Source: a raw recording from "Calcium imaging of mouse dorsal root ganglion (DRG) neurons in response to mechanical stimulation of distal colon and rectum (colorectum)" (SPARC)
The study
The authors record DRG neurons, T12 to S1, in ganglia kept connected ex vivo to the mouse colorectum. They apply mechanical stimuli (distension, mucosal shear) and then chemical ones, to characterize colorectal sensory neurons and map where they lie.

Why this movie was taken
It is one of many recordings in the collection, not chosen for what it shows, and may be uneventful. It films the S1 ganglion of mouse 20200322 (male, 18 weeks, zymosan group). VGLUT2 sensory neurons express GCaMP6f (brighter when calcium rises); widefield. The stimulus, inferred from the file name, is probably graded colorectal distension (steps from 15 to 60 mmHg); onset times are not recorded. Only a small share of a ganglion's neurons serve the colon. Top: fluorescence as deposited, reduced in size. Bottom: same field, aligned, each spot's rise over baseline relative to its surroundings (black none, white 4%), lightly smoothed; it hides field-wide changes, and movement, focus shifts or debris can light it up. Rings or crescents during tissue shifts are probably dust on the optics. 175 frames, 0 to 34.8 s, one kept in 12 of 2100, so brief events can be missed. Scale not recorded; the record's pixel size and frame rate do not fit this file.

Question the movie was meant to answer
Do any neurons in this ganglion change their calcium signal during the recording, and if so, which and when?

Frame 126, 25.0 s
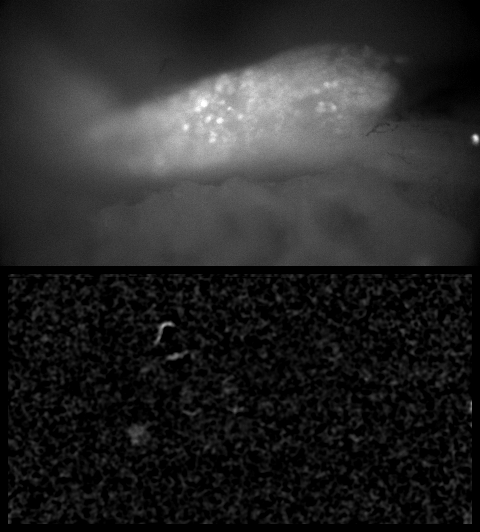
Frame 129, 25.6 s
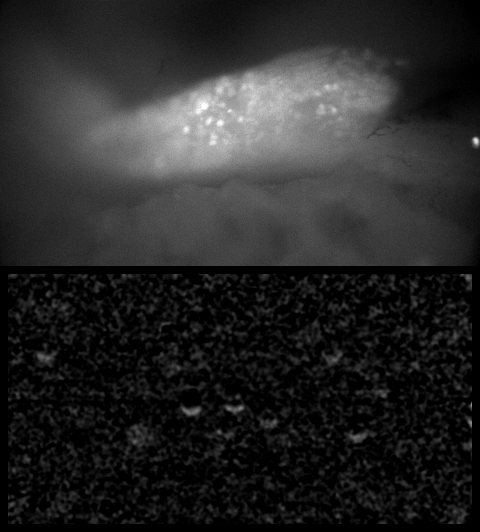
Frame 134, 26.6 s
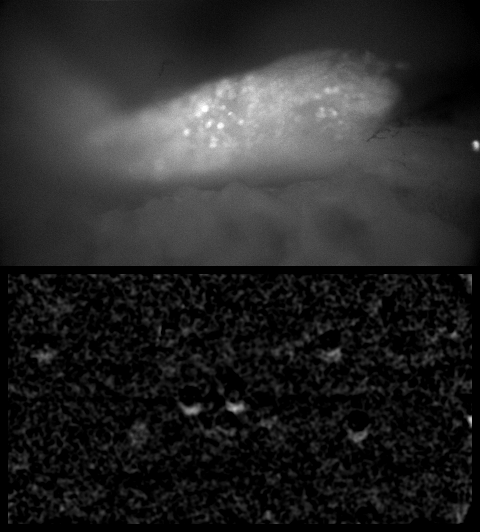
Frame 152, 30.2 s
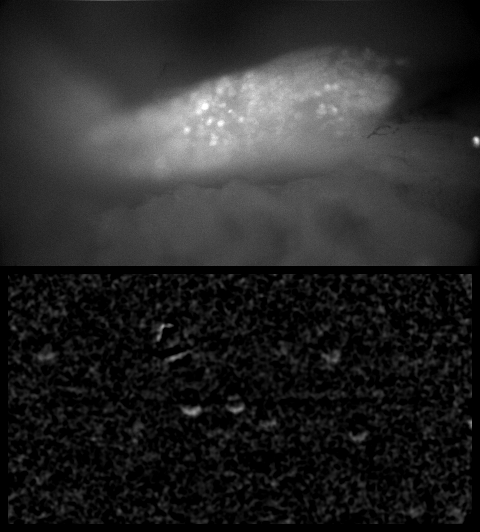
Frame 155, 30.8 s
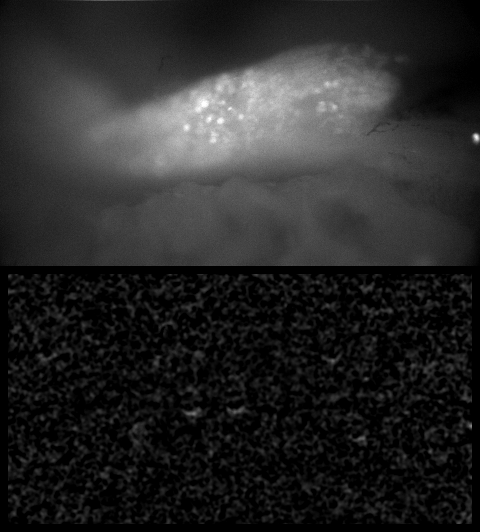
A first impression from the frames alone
A small neuron fires its strongest burst about 4 s into the last probable stretch and recovers at once. Frames: a compact spot flickers at about 2-6% from 26.8 s, peaks near 8.5% at 28.8 s, when it is the brightest point in the rise map, and is at baseline by 30.2 s. The tissue is nearly still from 27.4 to 29.4 s and the neighbouring crescents do not change shape, so displaced dust does not explain the peak. Inference: late, building discharge during a held stretch, as a high-threshold or slowly recruited ending could give, in contrast to the early, adapting tonic neuron. The crescent beneath it makes the weaker flickers less certain than the peak.

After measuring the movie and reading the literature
A real neuron, but its stretch link is unproven
A faint nerve cell really does flash most strongly late in the last presumed stretch of the gut, but it also fires early in the first stretch, skips the second and fires once after the last, so one recording cannot show that it needs strong stretch.

The missing tests come first. This ganglion has one distension movie, with no repeat of the steps, no rest recording, no pressure trace and no nerve block, so what drives the cell is untested.

The first reader nevertheless saw something real. A faint soma below the bright cluster brightens at 28.8 s and is back at baseline by 30.2 s. With the tissue nearly still, it is the strongest local change in the ganglion's deposited fluorescence (z 7.8; next 4.1). The aligned peak is 7.4% above the level that follows; separating dust on the optics leaves 4.7%. Against quiet frames at the same camera row, the cell beats all 12 control points in 6 of 7 windows. The exception is 26.6-28.2 s, part of the weak flicker before the peak. The same soma is active in the one other movie of this ganglion, during mucosal shear, with the tissue almost still. Processing inflated the size but did not make the event.

The biological reading is weaker. Jumps of the tissue suggest four 5-s holds, matching the published 15, 30, 45 and 60 mmHg steps; the pressures are inferred. The large event then falls about 4 s into the last and presumably strongest step. A single counting rule finds six events: two in step 1, none in step 2, one in step 3 that outlasts it, two in step 4, and one about 4 s after step 4. A high-threshold ending should not fire in step 1 and skip step 2.

Nor can I claim that the cell ignores stretch. Five of six events begin in a step, which chance would give about one time in five, and the cell was silent for 5 s before the first step. Activity in steps is not reliably higher (p 0.19; 0.13-0.26 with shifted edges). The second half is stronger in steps 3 and 4 but weaker in step 1. The low p for step 4 alone, 0.05, followed its selection.

The most likely account is a neuron with irregular, clustered discharge: a colorectal ending following slow contractions, or a neuron of another tissue firing spontaneously. An unreliable low-threshold stretch ending remains possible. Shear is not shown to drive it, since shear onset is unknown, and nothing ties it to zymosan.

The nearest work sorts S1 colorectal neurons by threshold and shear response; spontaneous ganglion activity is known from GCaMP imaging, proved there with lidocaine. What is added is one cell in one ganglion. Repeated steps, a long rest recording and pelvic nerve block, at full frame rate with pressure recorded, would decide.

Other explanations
1) High-threshold or slowly recruited ending (0.08). For: largest of 6 events is late in step 4; late bias in steps 3 and 4. Against: 2 events in step 1, none in step 2, one starting after step 4.
2) Stretch-driven ending with a low threshold and unreliable firing (0.22). For: 5 of 6 events start in a step; silent before step 1. Against: skips step 2; post-step event; p 0.13-0.26. Not excluded.
3) Dust, particle, motion or focus (0.05). For: the spot crosses a dust-disc edge, which inflates the map; the 26.6-28.2 s window fails the row-matched test. Against: 6 of 7 windows pass, and it repeats in the nearly still shear movie.
Within the main explanation, and not separable here: a colorectal ending following slow gut contractions (no wall or pressure record; tissue position rho 0.18 with p ignoring autocorrelation, speed rho 0.04), or a non-colonic neuron with spontaneous or cut-axon discharge (3.3% of VGLUT2-lineage L5-S1 neurons were colorectal by tracer).

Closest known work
Nearest: PMC6513768 (opened, parts): same group and preparation type; 8.3% of 791 colorectal neurons in S1, 45.5% of those high-threshold and none muscular-mucosal; classes come from responses to steps and shear. Same: S1 GCaMP6f neuron, same stimuli. Differs: this cell fits no class cleanly and is active in both recordings without being shown to be driven by either. 
PMC7991386 (opened): same dataset family and classes; no such cell described in the passages read. 
PMC11017743 (opened, selected passages): spontaneously active L4 DRG neurons by in vivo GCaMP6s in inflammation, proved by lidocaine block; that proof is missing here. 
PMC3791392 (opened, selected passages): maintained calcium discharge in rectal afferent endings under held stretch, none when slack; endings, not somata. 
PMC6288476, PMC4220011: search listing only, not opened. 
Left as new: one example of irregular firing in one S1 cell; no new principle.

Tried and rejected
A first, unregularised split of tissue and dust layers diverged; discarded and replaced by a damped least-squares fit. In step 4 the bright cluster somata show residual movement dipoles and slow offsets of 2-3%, so the layer fit is imperfect there; they lie left of the cell, where residual movement is larger. The left crescent near (191,134) stays high through step 4 without a peak and serves as dust control. A window at 25.0 s was not significant (z 3.2). Single-frame falls such as 2.7 to 0.3% at 27.4 s are within those at quiet points (to -3.0%), so flickers cannot be read as spikes; falls this fast are also quicker than the paper's 1.31 s single-spike transient. A second active soma near (188,108) in the shear movie at 16 s (z 12.2) shows the method finds other cells. The soma near (160,158) was not assessed.
Processing: the rise map's baseline, surround subtraction and smoothing plus dust inflate the amplitude, and time smoothing broadens the event. They did not create it, since it is in uncorrected, unsmoothed-in-time frames. Keeping 1 frame in 12 can hide or split brief events, so the count of 6 is specific to this excerpt and rule.

